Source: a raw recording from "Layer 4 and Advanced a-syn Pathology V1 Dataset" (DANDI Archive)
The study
Alpha-synuclein preformed fibrils, which seed Lewy-like aggregates, were injected into mouse primary visual cortex (V1). Neuronal calcium was imaged there in vivo to follow activity in layer 4 (3-6 months after injection) and, in another mouse line, at an advanced stage of pathology.

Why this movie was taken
It is one of many runs across mice, ages and conditions, not chosen for its content. Live Scnn1a-Cre:GCaMP8s mouse 1805, V1, 5 months after injection; the file does not say whether it received fibrils or was a control. Two-photon imaging of GCaMP8s, mainly in layer 4 excitatory neurons; it brightens when they fire and does not label aggregates. The run is labelled DG, read as drifting gratings; stimulus times are not stored. Left: fluorescence. Right: dF/F in the same field against each pixel's 30th percentile, 0% (black) to +77% (white); fine speckle is noise, embossed edges are tissue motion. The 150 frames cover 59.6 s, 0.4 s apart, each averaging 4 raw frames (10 Hz), so fast events are blurred. It is an excerpt (raw frames 557-1156 of 1500), rigidly aligned and smoothed. Depth and scale not recorded.

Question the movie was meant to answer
Which cells in this V1 field change in calcium signal during a visual stimulation run, when, and how are any changes distributed across cells and time?

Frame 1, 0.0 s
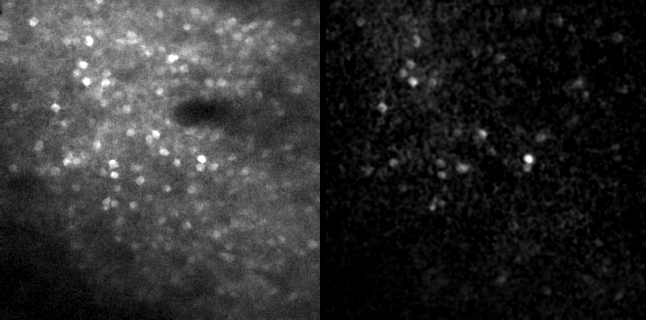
Layer 4 of primary visual cortex is the main entry point for thalamic input, and the Scnn1a-Cre excitatory neurons here normally combine that drive with recurrent excitation and local inhibition, then pass it mainly to layer 2/3. When a neuron spikes, calcium enters through voltage-gated channels and GCaMP8s brightens; the signal fades as pumps and exchangers clear calcium. Many small, closely packed somata sit in a haze, probably of labelled neurites and out-of-focus cells, and the unlabelled oval among them is probably a blood vessel. Drifting gratings would be expected to recruit cells according to their orientation, direction and receptive-field preferences; the wider study asks whether synuclein pathology alters such activity, but this animal's treatment is unknown.

At the start, mid-run, activity is sparse. One soma near the vessel is far above its own baseline, with a weaker neighbour touching it, while a loose cluster on the far side of the vessel and roughly a dozen scattered cells are moderately raised. Most other visible somata stay near baseline, including some with bright resting fluorescence, which may reflect indicator level more than firing. The active cells could be responding to a grating or firing spontaneously; one frame cannot separate these, or show whether calcium is rising or decaying. The crescent-shaped signal at one soma may be partly tissue motion.

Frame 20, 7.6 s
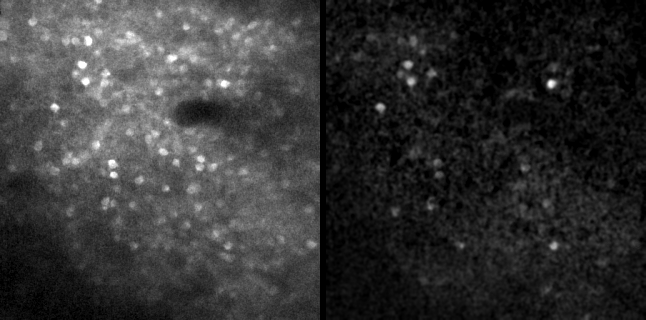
Activity passes from one small set of layer 4 cells to another rather than rising across the population. The soma that dominated at the start, beside the vessel, loses about 40% of its signal by 0.8 s, lingers to about 4 s and is near baseline by about 5 s. GCaMP8s normally decays within about a second of brief firing, so the lingering signal probably means spiking tapered off rather than stopped at once. Meanwhile an isolated cell, far out on the other side of the loose cluster, roughly doubles within 0.4 s, is the brightest in the field at 0.8 s and fades by 1.6 s, as expected of a short burst. Other cells peak in turn: one of a touching pair near 4 s, a member of the loose cluster near 5-6 s, an isolated cell far below the vessel near 6.4-6.8 s, and now a soma on the opposite side of the vessel, still climbing. The cluster stays partly active throughout, though its strongest member changes.

Staggered peaks could reflect different tuning as gratings change, or spontaneous firing. The field-wide dip near 2.4 s dims quiet somata and the vessel about as much as the tissue, so a shared brightness change explains it better than a lull in neuropil activity.

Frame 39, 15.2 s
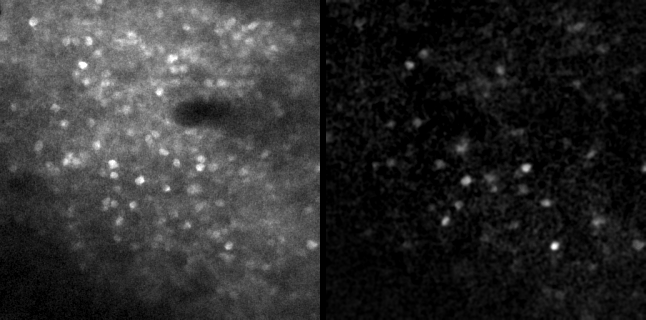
Layer 4 activity now includes sustained as well as brief responses, still confined to scattered cells. One member of the loose cluster strengthens by 8.8 s and stays strong until about 14 s, and a distant soma rises by 8.8 s and is still well above baseline at 15.2 s. Because this far outlasts GCaMP8s decay, both cells probably kept spiking or fired repeated bursts. The strongly active soma beside the vessel at 7.6 s holds until about 10 s, then fades by 14 s, while two other isolated cells are strong near 8.8 s and soon weaken.

More cells join near 10 s, and a different pair dominates at 14 s: one had also been active at 11.2 s, the other flares after near-silence at 12.8 s, and both are falling by 15.2 s. Active and quiet cells lie close together, as expected from the intermixed tuning known in mouse V1, though ongoing recurrent activity could look similar. The field-wide dip at 12.8 s also dims background tissue, so a brightness or focus shift is as plausible as a lull in firing.

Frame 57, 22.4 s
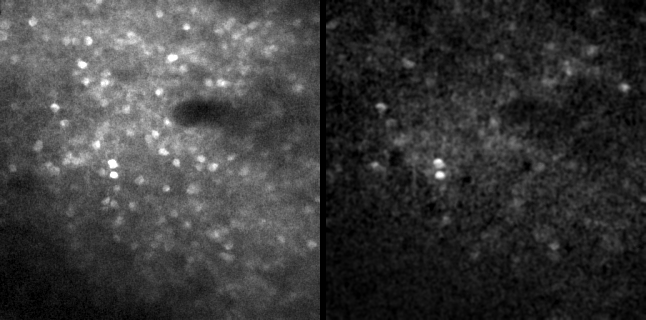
Two touching layer 4 cells, well below the loose cluster, now hold the most persistent activity, but each follows its own course. The lower soma climbs to a peak near 18.8 s and stays strong, while the upper one brightens at 17.6, 20.0 and 22.4 s and weakens in between. They therefore probably receive different net drive, the upper cell firing in repeated bursts.

A soma far from this pair, in the cluster, is strong from about 16.4 to 20.0 s, then fades close to baseline, and another joins from about 18.8 to 21.2 s. Two separated cells, both active at 15.2 s, dip and flare together at 17.6 s, then decline, hinting at shared input or tuning, though coincidence is possible.

The diffuse rise at 22.4 s is field-wide: tissue brightens by about 12%, most somata rise with it, and in raw fluorescence the vessel rises at least as much. Shared brightness or out-of-focus signal is therefore as likely as neuropil activity. A few quiet somata look dark mainly because they stay at their own baseline while their surroundings brighten.

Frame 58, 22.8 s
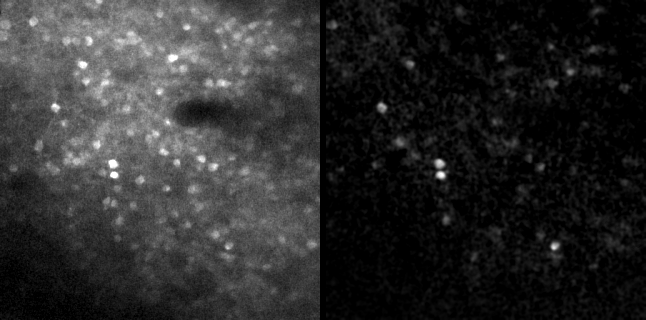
The two touching layer 4 cells stay strongly active while the diffuse signal around them collapses within 0.4 s, so their calcium is not simply following the field-wide change. The upper cell's latest flare has now lasted at least two frames, probably through continued spiking, though residual calcium and the frame averaging could carry some of it.

Far from this pair, well below the vessel, a soma that was faint at 22.4 s now stands out clearly. Its signal rises while the background falls, so fast calcium entry from a spike burst is the likeliest cause. A third soma, well to the other side of the pair, stays moderately raised.

The somata that looked dark at 22.4 s do not recover: their own fluorescence stays within a few percent of baseline while their surroundings fall from about 13% to 2%. They were probably quiet cells seen against a brighter background, so no focus shift is needed. A brief neuropil event or shared brightness change remains possible.

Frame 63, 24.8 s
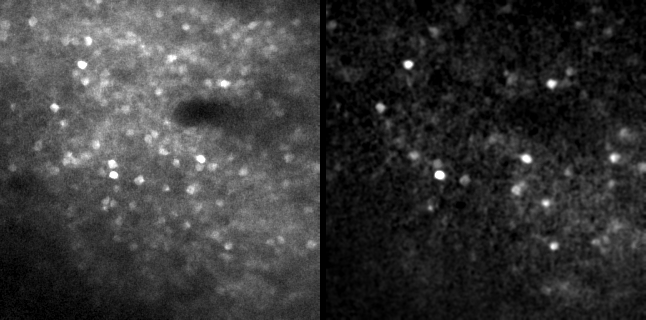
Layer 4 moves from sparse activity to broader recruitment within about 0.8 s. Until 24.0 s few cells are strongly active, and the soma far beyond the pair weakens while a cell near it peaks briefly. At 24.4 s several separated cells brighten together, including one just above the vessel, and by 24.8 s more below the vessel have joined. They do not move as one: a soma on the pair's side of the field flares at 24.4 s and is already falling, while a cell below the vessel is still climbing.

The touching pair splits again. Both cells sag by 24.0 s, then the lower recovers strongly while the upper falls toward baseline, supporting different net drive.

Near-synchronous recruitment suggests shared input, perhaps a new grating or a change in behavioural state. The diffuse signal also rises, unevenly and strongest below the vessel on the side away from the pair. Because somata stay sharp and brighten with it, neuropil activity is more plausible here than at 22.4 s, though some motion or focus effect remains possible.

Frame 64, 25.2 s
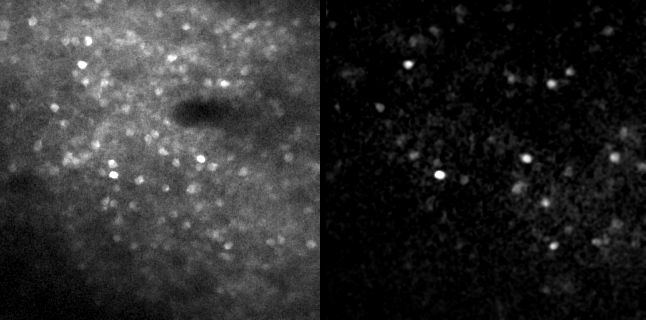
The broader recruitment stops growing, but layer 4 does not fall silent together. Most of the newly active somata below the vessel stay above baseline while dimming to different degrees, consistent with spiking that tapers off as pumps and exchangers clear calcium. The soma closest beneath the vessel stays strong, as does the lower cell of the touching pair, whereas its upper partner is now near baseline, extending their divergence. The soma on the pair's side that flared at 24.4 s falls further, so its response was brief. One small soma above the vessel brightens against this trend, probably through fresh firing.

Diffuse signal drops across almost the whole field within 0.4 s, including regions with few visible cells, so some of the somatic dimming may be shared background or brightness change. Far below the vessel, the haze still stands about 8% above baseline while tissue elsewhere is back at baseline; at 24.8 s it was 21% against 6%. Local activity in neuropil or out-of-focus cells therefore probably made up most of that earlier rise there and is now fading, on top of a smaller shared change.

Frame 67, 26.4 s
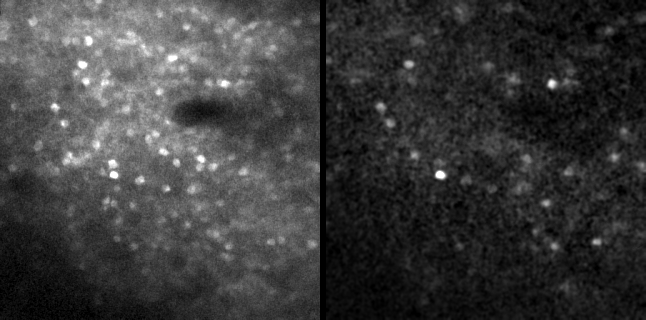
Layer 4's brief broad recruitment has largely died away, leaving a few persistent cells and some new ones. The soma closest beneath the vessel loses about a third of its signal by 25.6 s and roughly half by 26.0 s, and is weak by 26.4 s, a decline that suggests its spiking tapered and calcium was being cleared. The lower cell of the touching pair stays very bright throughout with its partner only faint, so the lower cell is probably still firing repeatedly.

Above the pair, one soma holds strong until 26.0 s and then eases, while another, dim at 25.2 s, strengthens over the next two frames. A close neighbour of that cell stands out only at 26.4 s, as does a soma far below the vessel, probably through new firing. The soma just above the vessel sags by 26.0 s and then rebounds.

Diffuse signal nearly vanishes on the vessel side at 26.0 s, then rises field-wide at 26.4 s, even where few cells are visible. Small somatic dips and recoveries matching it may be shared background or brightness changes, but the handover between cells exceeds it.

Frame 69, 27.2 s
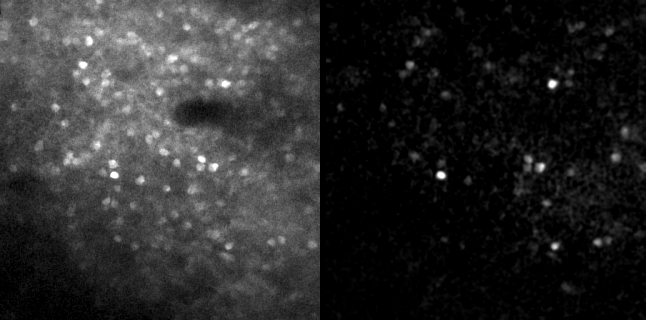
Layer 4 activity shifts from cells around the touching pair to cells below the vessel. One member of a tight trio there flares from near baseline by 27.2 s, while the other two brighten less. Calcium entry during a fresh spike burst is the likeliest cause, since the rise comes as the surrounding signal falls. Farther below the vessel, a soma strengthens at 26.8 s and stays bright, so it probably keeps firing.

Above the pair, one soma peaks at 26.8 s and then weakens, while two neighbouring cells fade almost to baseline, one starting earlier than the other. A cell beside the pair brightens only briefly at 26.8 s. The pair's lower member and the soma just above the vessel stay strong, indicating continued drive.

Diffuse signal collapses across most of the field at 27.2 s, perhaps through focus or brightness change, and may exaggerate the fading. Haze survives where it was strongest at 24.8 s, strengthening the case for local neuropil activity, though uneven tissue motion remains possible.

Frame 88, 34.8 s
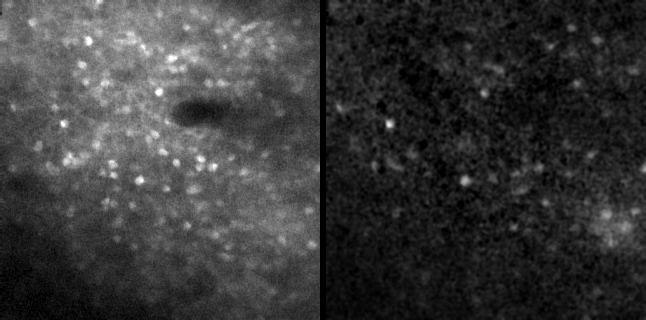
Layer 4 activity hands over to new cells and then partly returns to them. The touching pair's lower member, active since about 18 s, weakens by 28.4 s and is weak by 30 s, so its sustained firing probably ended. A third cell beside it does the reverse, rising by 28.4 s, staying up to about 30 s and fading by 31 s. The far soma with high resting fluorescence, far above the vessel, flares at 28.0-28.4 s. The soma just above the vessel holds to 28.4 s, then fades. In the trio below the vessel, the cell that flared at 27.2 s falls and its upper neighbour becomes intense from 29.2 s and remains strong at 31.2 s, suggesting separate drive to adjacent cells.

Recruitment is broadest so far at 29.6-30.0 s. A soma between pair and trio flares at 29.6 s, weakens by 32.4 s, fires strongly again at 33.2-33.6 s and is decaying now. A distant cell on the pair's side is strong at 29.6 s and again at 33.2 and 34.8 s. Their recurrence, with partly shared timing, could reflect recurring visual drive or spontaneous bursts.

A local haze has appeared far below the vessel since 34.4 s, probably neuropil or out-of-focus cells.

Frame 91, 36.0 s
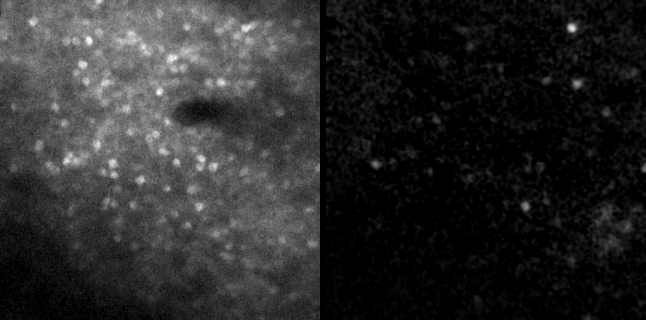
Layer 4 activity passes to new, widely separated cells within about a second. The distant soma on the pair's side and the one between pair and trio both sink to near baseline by 35.6 s, a decline compatible with GCaMP8s decay after their bursts ended. A soma far above the vessel climbs from a weak signal to strong by 35.6 s and holds there. Below the vessel, a soma first faint at 35.6 s is clearly active at 36.0 s, while another just above the vessel strengthens. They rise as the background falls, so fresh firing is the likeliest cause. One trio member rises only briefly at 35.2 s.

The local haze far below the vessel peaks around 35.2 s, then fades but outlasts the field-wide drop. Its brightest spots change from frame to frame, which suggests several nearby or out-of-focus cells and their neurites active at slightly different times. This favours a local patch of activity over uniform brightness drift, though local motion could shift the spots. Whether a grating drove it cannot be told.

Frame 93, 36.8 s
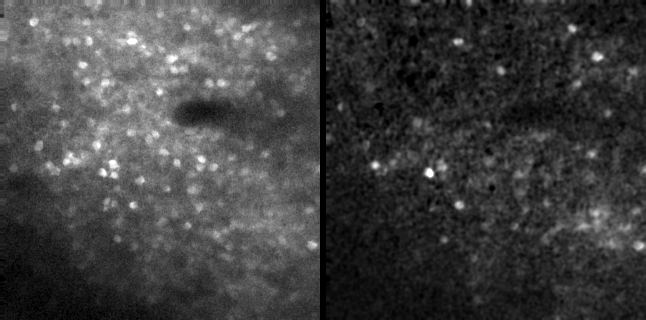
Layer 4 recruits another scattered set of cells within 0.8 s while the previous set declines. On the pair's side, one soma rises from near baseline at 36.0 s to strong at 36.4 s and is the brightest at 36.8 s; a smaller one nearer the vessel follows more slowly. Both also brighten in raw fluorescence, so a climbing spike burst is the likeliest cause. A cell farther out strengthens at 36.4 s and then eases slightly. Two others above the vessel, far apart, appear only at 36.8 s, and one between them builds from 36.4 s.

The soma below the vessel fades from 36.0 s to near baseline, and those just above and far above weaken by 36.8 s, probably as firing tapers and calcium clears.

Diffuse signal rises field-wide, and most somata rise with it. The few that look dark stay near their own baseline, so they are probably quiet cells against a brighter background. The distant haze climbs more, to about a third above baseline against a tenth elsewhere, which supports local activity there. It also becomes streaked, perhaps active neurites.

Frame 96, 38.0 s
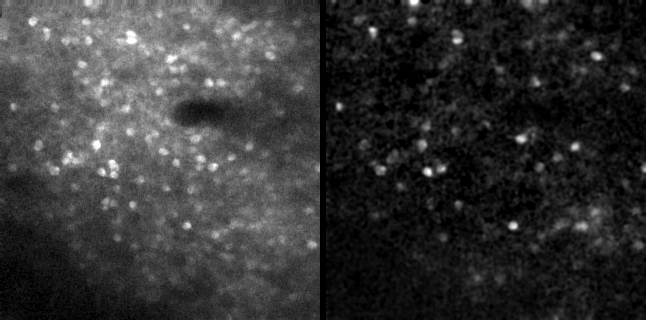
Layer 4 hands activity to another scattered set, with sharp onsets below the vessel. A soma just beneath it and another farther below go from near baseline at 37.2 s to strong at 37.6 s, and both stay strong at 38.0 s. Rises this fast as the background falls, with the farther cell also brightening in raw fluorescence, point to fresh spike bursts. A third soma below the vessel is moderate at 37.2 s and strong only at 38.0 s, while its close neighbour fades from 36.8 s: again, neighbours on separate time courses.

On the pair's side, the strongest soma at 36.8 s stays high, probably still firing, as the cell beside it strengthens from 37.6 s. The cell farther out and the smaller one nearer the vessel decay. Far above, a soma brightens by 38.0 s.

Field-wide signal falls, yet the distant haze's main bright spots stay in place. This favours local active cells or neurites there, and weakens my suggestion that its streaks came from shifted tissue.

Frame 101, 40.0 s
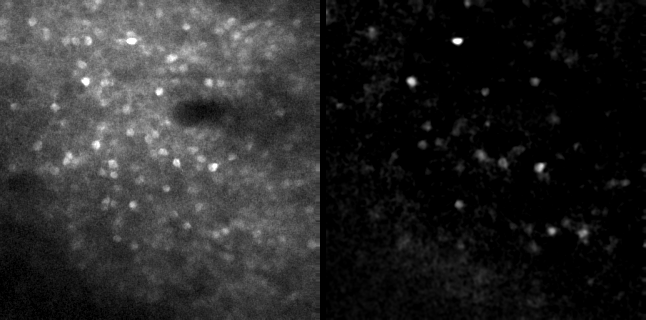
Layer 4 shows a smaller, well-separated active set after a tissue movement, which limits how far its silence can be read. A jerk smears the field at 38.4 s. The cells are sharp again soon after, but the picture does not return to its earlier form: about a dozen somata that were prominent earlier, including both cells of the touching pair and the soma beneath the vessel, now sit well below their own baselines. The tissue has therefore probably moved in depth and stayed there, so these cells are partly out of focus and cannot be called quiet. The strongest soma on the pair's side, its neighbour, and those that flared just beneath and farther below the vessel are also faint or gone by 39.2 s; ended bursts and lost focus could both contribute.

Other changes are too abrupt for a steady shift. A soma far on the pair's side goes from near baseline at 39.2 s to intense at 39.6 s, while one below the vessel strengthens, probably through fresh spiking. In two touching cells far above, both are strong at 38.8 s, then the upper fades and the lower stays bright to 40.0 s.

The distant haze thins, leaving two compact spots, probably somata, which supports local cellular activity there.

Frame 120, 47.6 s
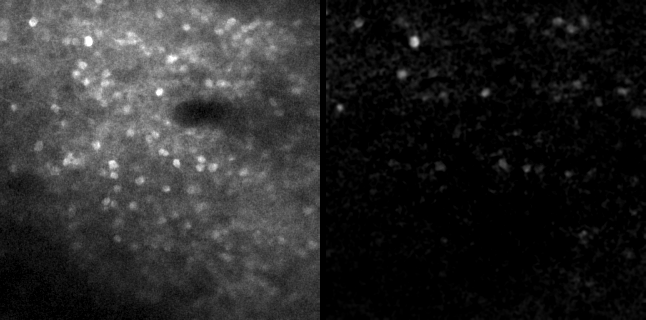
Layer 4 replaces its small active set almost completely, with a burst of recruitment in between. The strong soma on the pair's side fades by 41.6 s. The cell far above and the one below the vessel sag around 41 s, strengthen again from 41.6-42.0 s, stay strong to about 43.2 s and are weak by 44.4 s. This outlasts GCaMP8s decay, so both probably fired repeatedly.

Between 42.0 and 43.2 s at least nine other scattered cells switch on, in several steps rather than together, and most fade by about 45 s. A soma close to the vessel becomes intense at 42.4 s, drops by 43.6-44.4 s and is intense again at 44.8-45.2 s, which favours a renewed burst. The tissue still sits at the shifted depth until about 43.6 s and drifts back over the next few seconds, so different cells may be in view, but a steady shift would not make them rise and fall one after another.

Diffuse signal rises locally around and over the vessel at 42.4 s while the tissue far below it stays flat, so local neuropil or out-of-focus cells probably contribute. The fall at 44.0 s and rise at 46.0-46.4 s are field-wide and harder to interpret. Another soma far above is strong by 46.4 s and persists. By 47.6 s activity below the vessel is weak.

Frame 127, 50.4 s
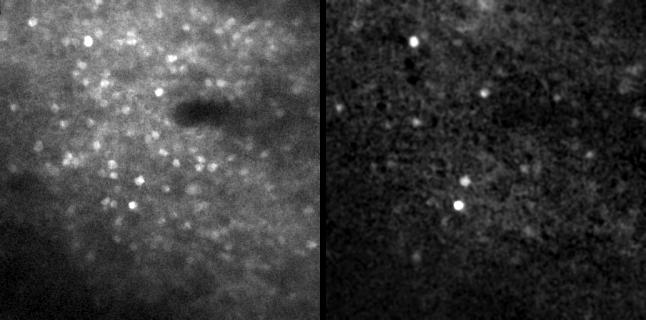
Layer 4 builds a small, widely separated ensemble, mixing renewed activity in one cell with fresh recruitment elsewhere. The soma far above the vessel, strong at 47.6 s, weakens by 48.8 s, recovers by 49.6 s and is intense from 50.0 s. This dip and return suggest a second spike burst before calcium was fully cleared. A soma beside the vessel also dips at 48.0-48.4 s, but recovers earlier, by 48.8 s, and then holds, so the two cells probably do not simply share one drive.

Below the vessel, two nearby cells come on in sequence. The upper, the same soma that fired at 29.6 and 33.2-33.6 s, jumps within 0.4 s at 49.2 s, sags slightly to 50.0 s and strengthens again; the lower builds steadily from 49.2 s and is the stronger at 50.4 s. They also brighten in raw fluorescence, which favours fresh, continuing spiking. Similar tuning or shared local input could explain their close timing.

Diffuse signal climbs again by 50.4 s across the field, and in raw fluorescence the vessel rises as much as the tissue, so a shared brightness or out-of-focus change is as likely as neuropil activity. Two somata beneath the far cell look dark because they stay near their own baseline.

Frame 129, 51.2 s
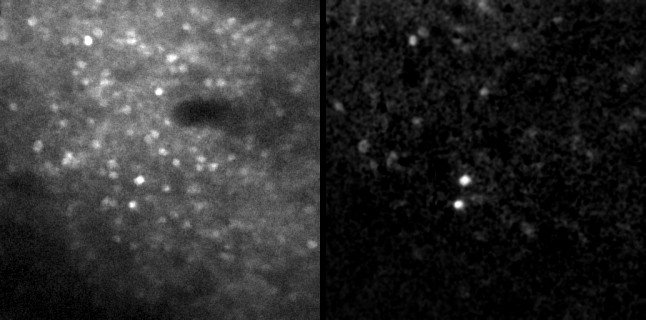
Layer 4's small ensemble narrows to the two nearby cells below the vessel, as the far soma and the one beside the vessel lose drive. The upper of the two climbs from moderate to intense by 50.8 s and holds, while the lower, which was stronger at first, stays intense and eases only slightly by 51.2 s. Both remain high as the diffuse signal falls, so continued spiking is likely. Their close onset but staggered peaks suggest partly shared input, with each cell integrating it differently.

The far soma drops steeply by 50.8 s and further by 51.2 s, consistent with calcium clearance after its second burst. Its raw fluorescence stays bright, so it probably has high resting signal. On the pair's side, two somata emerge faintly as rims at 51.2 s; weak firing or a small tissue shift could explain them.

Diffuse signal falls from about a tenth above baseline to a few percent across the field, including where few cells are visible. That again fits a shared brightness or out-of-focus change as well as neuropil activity.

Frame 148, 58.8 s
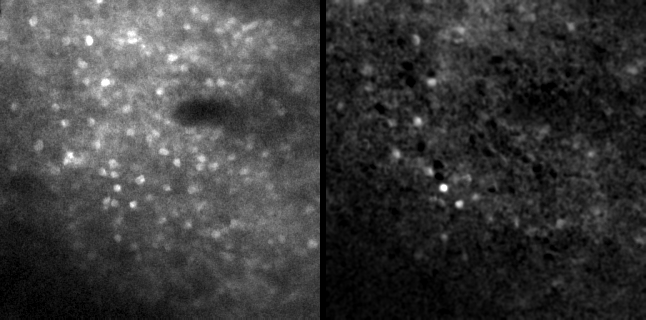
Layer 4 lets its two-cell ensemble below the vessel come apart, then recruits a looser set of cells around it. Both cells are still strong at 52.4 s, but the upper then drops, to about half by 53.6 s and close to baseline by 55.6 s. The lower weakens yet stays moderately active, then strengthens again at 58.4-58.8 s, probably through repeated firing. This supports partly separate drive.

A close neighbour of these two appears at 53.2-53.6 s, weakens by 56.4-57.6 s, then rises sharply to become intense at 58.8 s; it also brightens in raw fluorescence, favouring a renewed burst. The soma beside the vessel flares once more at 53.6 s and fades. A member of the trio below the vessel flares from near baseline at 54.4 s and falls by about half within 1 s, as after a short burst. The far soma falls silent by 52.4 s, is strong again at 56.4-57.6 s and declines, so it recurs without following either cell below.

Several other somata rise from 56.4 s along with a field-wide haze, which may inflate these weaker signals. The dark patches beside some of them include the earlier touching pair, now at or slightly below its own baseline while the tissue around it brightens.

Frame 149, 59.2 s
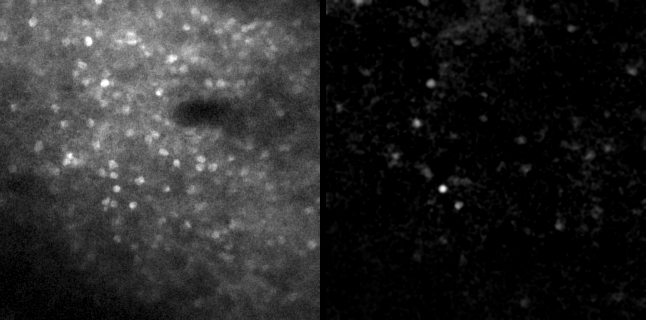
Layer 4 ends the excerpt with only a few cells clearly active, because most of the looser set recruited since 56.4 s does not outlast the haze. The close neighbour that became intense at 58.8 s stays by far the strongest, while the lower cell of the former two-cell ensemble falls to a moderate level. Their different fates within 0.4 s suggest that the neighbour kept spiking, or still holds calcium from its burst, while firing in the lower cell tapered. Two isolated somata above them dim but remain raised, so their activity was probably real; two others nearer the pair fade to weak patches.

Diffuse signal collapses almost everywhere, in the vessel as well as the tissue. The somata that looked dark do not brighten; they stay at or slightly below their own baseline while their surroundings fall to meet them, repeating the pattern at 22.8 s. A shared background or brightness change therefore probably inflated the weaker rises, although brief neuropil activity could have contributed. A few somata beside and below the vessel now show faintly, too weakly to call new firing.

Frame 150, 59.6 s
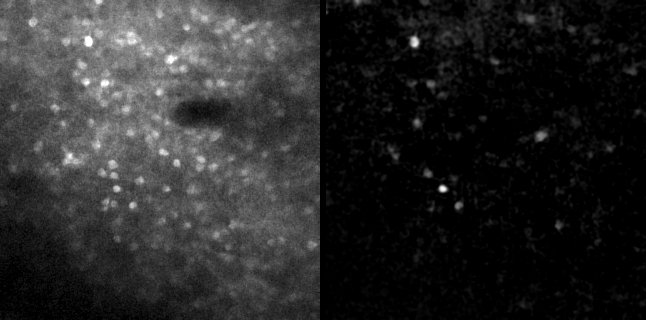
Layer 4 closes the excerpt by recruiting two widely separated cells while most of the earlier set keeps fading. A soma far above the vessel goes from faint to intense within 0.4 s and also brightens in raw fluorescence. It is the far soma that flared at 28.0-28.4 s and fired repeatedly from 46.4 s, so this is probably another spike burst on top of a high resting signal. Just below the vessel, a soma near baseline at 59.2 s becomes moderately active, while a faint signal beside it fades. Background stays low and other somata hold their positions, so calcium entry from new firing explains both onsets better than a field-wide brightness or focus change.

The close neighbour below the vessel stays intense, probably still spiking, while its lower companion and the two isolated somata weaken further, as expected when calcium is cleared. To the end, activity is scattered and recurs on separate schedules; without stimulus times, grating-driven and spontaneous firing cannot be separated.

